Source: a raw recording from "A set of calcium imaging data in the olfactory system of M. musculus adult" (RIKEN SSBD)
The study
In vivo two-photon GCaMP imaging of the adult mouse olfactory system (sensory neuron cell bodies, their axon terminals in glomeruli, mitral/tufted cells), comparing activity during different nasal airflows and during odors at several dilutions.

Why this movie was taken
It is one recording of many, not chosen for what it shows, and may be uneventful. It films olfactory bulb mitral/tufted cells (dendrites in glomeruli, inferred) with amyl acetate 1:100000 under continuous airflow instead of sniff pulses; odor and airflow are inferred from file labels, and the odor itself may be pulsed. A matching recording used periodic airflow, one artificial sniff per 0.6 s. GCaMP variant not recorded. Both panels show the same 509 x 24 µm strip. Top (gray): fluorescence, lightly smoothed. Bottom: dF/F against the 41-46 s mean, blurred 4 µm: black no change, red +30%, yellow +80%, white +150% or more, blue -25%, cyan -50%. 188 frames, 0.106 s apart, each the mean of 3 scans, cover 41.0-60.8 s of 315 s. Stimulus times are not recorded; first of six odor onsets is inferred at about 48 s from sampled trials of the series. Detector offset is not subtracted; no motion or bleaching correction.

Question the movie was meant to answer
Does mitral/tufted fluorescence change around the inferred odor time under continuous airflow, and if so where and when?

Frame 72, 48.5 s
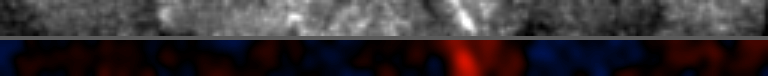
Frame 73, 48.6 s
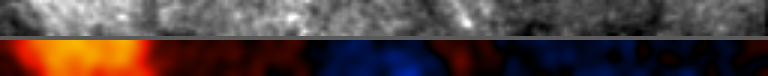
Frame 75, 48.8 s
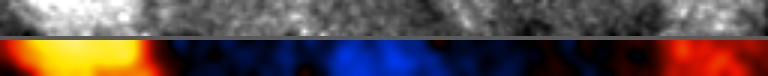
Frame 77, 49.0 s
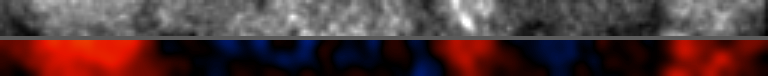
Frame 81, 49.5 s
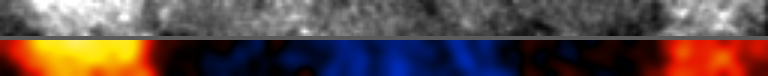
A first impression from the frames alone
Two near-equal all-or-none volleys 0.6 s apart under steady airflow, then complete silence. Seen: the group is near baseline at 48.5 s, about +50% at 48.6 s and +75% at 48.8 s. It falls to about +23% by 49.2 s, returns to about +77% at 49.4 s, and is quiet by 50.0 s with no third volley. The second volley matches the first, so these frames show no depression or adaptation before the response stops. Inference: no airflow pulse imposes the 0.6 s spacing, so the candidates are pulsed odor, residual breathing, or a regenerative burst shared by sister cells with a refractory pause. The abrupt end after two equal volleys suits a short gated input, or a network burst that terminates itself, better than gradual receptor adaptation.

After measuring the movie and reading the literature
Two odor responses, probably paced by the apparatus
Under steady airflow, one patch of the mouse smell centre flashes twice 0.6 seconds apart; in the one matching recording with artificial sniffs the same patch also flashes twice at that spacing, so the rhythm probably comes from odor delivery rather than from the brain, although no record of the odor valve was available to prove it.

The tests that would settle the cause cannot be run here: there is no odor-valve log, odor sensor, breathing trace, blank trial or view of the other five odor onsets. What follows is one onset in each of two recordings.

In this recording a mouse received amyl acetate while air was drawn steadily through its nose (inferred from file labels). One zone of mitral/tufted dendrites at the end of the strip rises from baseline to +84%, falls to +25%, returns to +85% and is flat by 50.0 s, against a baseline SD of 2.4%. All 10 sub-strips of the zone show the pair, 0.60-0.61 s apart. The tissue does not shift and no frames repeat. Averaging three scans per frame moves such an interval by at most about 0.03 s, so the pair is not made by the processing.

Two parts of the first description go too far. The second volley starts on the tail of the first; with decay removed it carries about 81% of its signal, so absence of depression is not shown. "All-or-none" needs several stimulus strengths. "Silence" applies to this zone only, since the far end keeps fluctuating.

What sets the 0.6 s? In the matched recording with artificial sniffs, the same zone also makes two main volleys 0.60 s apart, 0.11 s later on its own clock. The pair thus occurs in 2 of 2 movies, and its spacing equals the fitted sniff period, 0.5995 s. Sniffing alone would explain the periodic movie, so the weight falls on the continuous one, where the zone shows no 0.6 s rhythm outside the odor (0.003 versus 0.17 under periodic flow). The pacing seems to arrive with the odor. I infer that odor was pulsed at the rig's period for about two cycles, about 78% likely.

Several measurements do not help this reading. Far-end peaks are 0.76 s apart under continuous flow and 0.48 s under periodic flow. The middle zone's second dip is no deeper than ordinary fluctuations. Shared 0.6 s input across zones is therefore not demonstrated. The periodic movie has a weak third response that the continuous movie lacks, and one other zone has a marginal 0.6 s component outside the odor, so residual airflow pulses remain the main rival.

The record itself warns that the odor may be pulsed. The probable source, Iwata et al. 2017, could not be opened; the file label points to its Figure 7 or S7. The nearest paper opened, PMC9145232, already shows mitral/tufted cells following odor pulses, and PMC3027679 reports that steady clean airflow does not drive the slow rhythm in rats. The finding is real but probably ordinary; it would matter only if a valve log showed one smooth odor step.

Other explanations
(a) Residual 0.6 s modulation of nasal flow gating odor entry (imperfect continuous flow): fits the interval; the responding zone shows no such rhythm outside the odor, but the oblique-process zone has 0.036 at that period (96th percentile of periods; 1 of 6 zones, and the second highest, 88th, is the neighbouring zone), so a weak leak is not excluded. About 12%. (b) Animal's own breathing gating odor: would have to equal the rig period within about 0.03 s; no respiration trace. About 4%. (c) Regenerative burst with refractory pause, or a rhythm entrained by earlier sniffing: would have to match the rig period; the irregular far-end timing (0.76 s) means local dynamics are not excluded. About 5%. (d) Motion, duplicated frames, display scaling: disfavoured by shift <=0.3 px and a 35-SD change confined to one zone. About 1%.

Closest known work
Nearest opened: PMC9145232 (passages read): mouse mitral/tufted cells couple to odor pulses at 2 and 20 Hz, more than to constant odor in many cell-odor pairs. Same: output cells follow odor pulses. Differs: electrophysiology, breathing mice, known valve timing. PMC3027679 (passages read): in rats, continuous deodorized nasal airflow never induced the slow rhythm. Same: no slow rhythm under steady flow. Differs: rat, LFP and units, no odor pulses in that test. PMC6597857 (passages read): mouse GCaMP imaging with artificial inhalation; responses locked to each inhalation. Differs: 0.25 Hz, no continuous flow. PMC7378796 (passages read): respiration-locking; cites GCaMP6f decay near 150 ms, compatible with my 0.16 s fit, though the indicator here is unknown. PMC8127944 (search listing only, not opened): mitral/tufted activity structured by plumes. Left as new if the explanation holds: nothing beyond this example.

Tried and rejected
Gray-panel brightness as measure: contrast-stretched and clipped, gave +180%. My earlier claim that middle-zone dips and far-end rises show shared input: withdrawn as evidence after timing them. 0.6 s rhythm outside the odor in the continuous movie: not distinctive in 6 of 6 zones once the number of zones is considered, though one reached the 96th percentile. Registration of the periodic movie gave some 100-px jumps (method failure), so motion there was not assessed. Strict 'no adaptation': rejected after decay correction; the 81% is one event with a fitted time constant. In the periodic movie the second volley is not smaller in peak (+0.71 vs +0.68), so depression is not shown as a rule. Could the processing create the pair? Each frame averages 3 scans (0.106 s) and the panel is blurred only in space (4 um); simulation showed that sampling shifts a pair's interval by at most about 0.03 s, and it cannot turn one smooth rise into a 60-point trough. The 20 s excerpt hides the other five onsets, so reproducibility is unknown; the narrow strip hides the rest of the bulb.

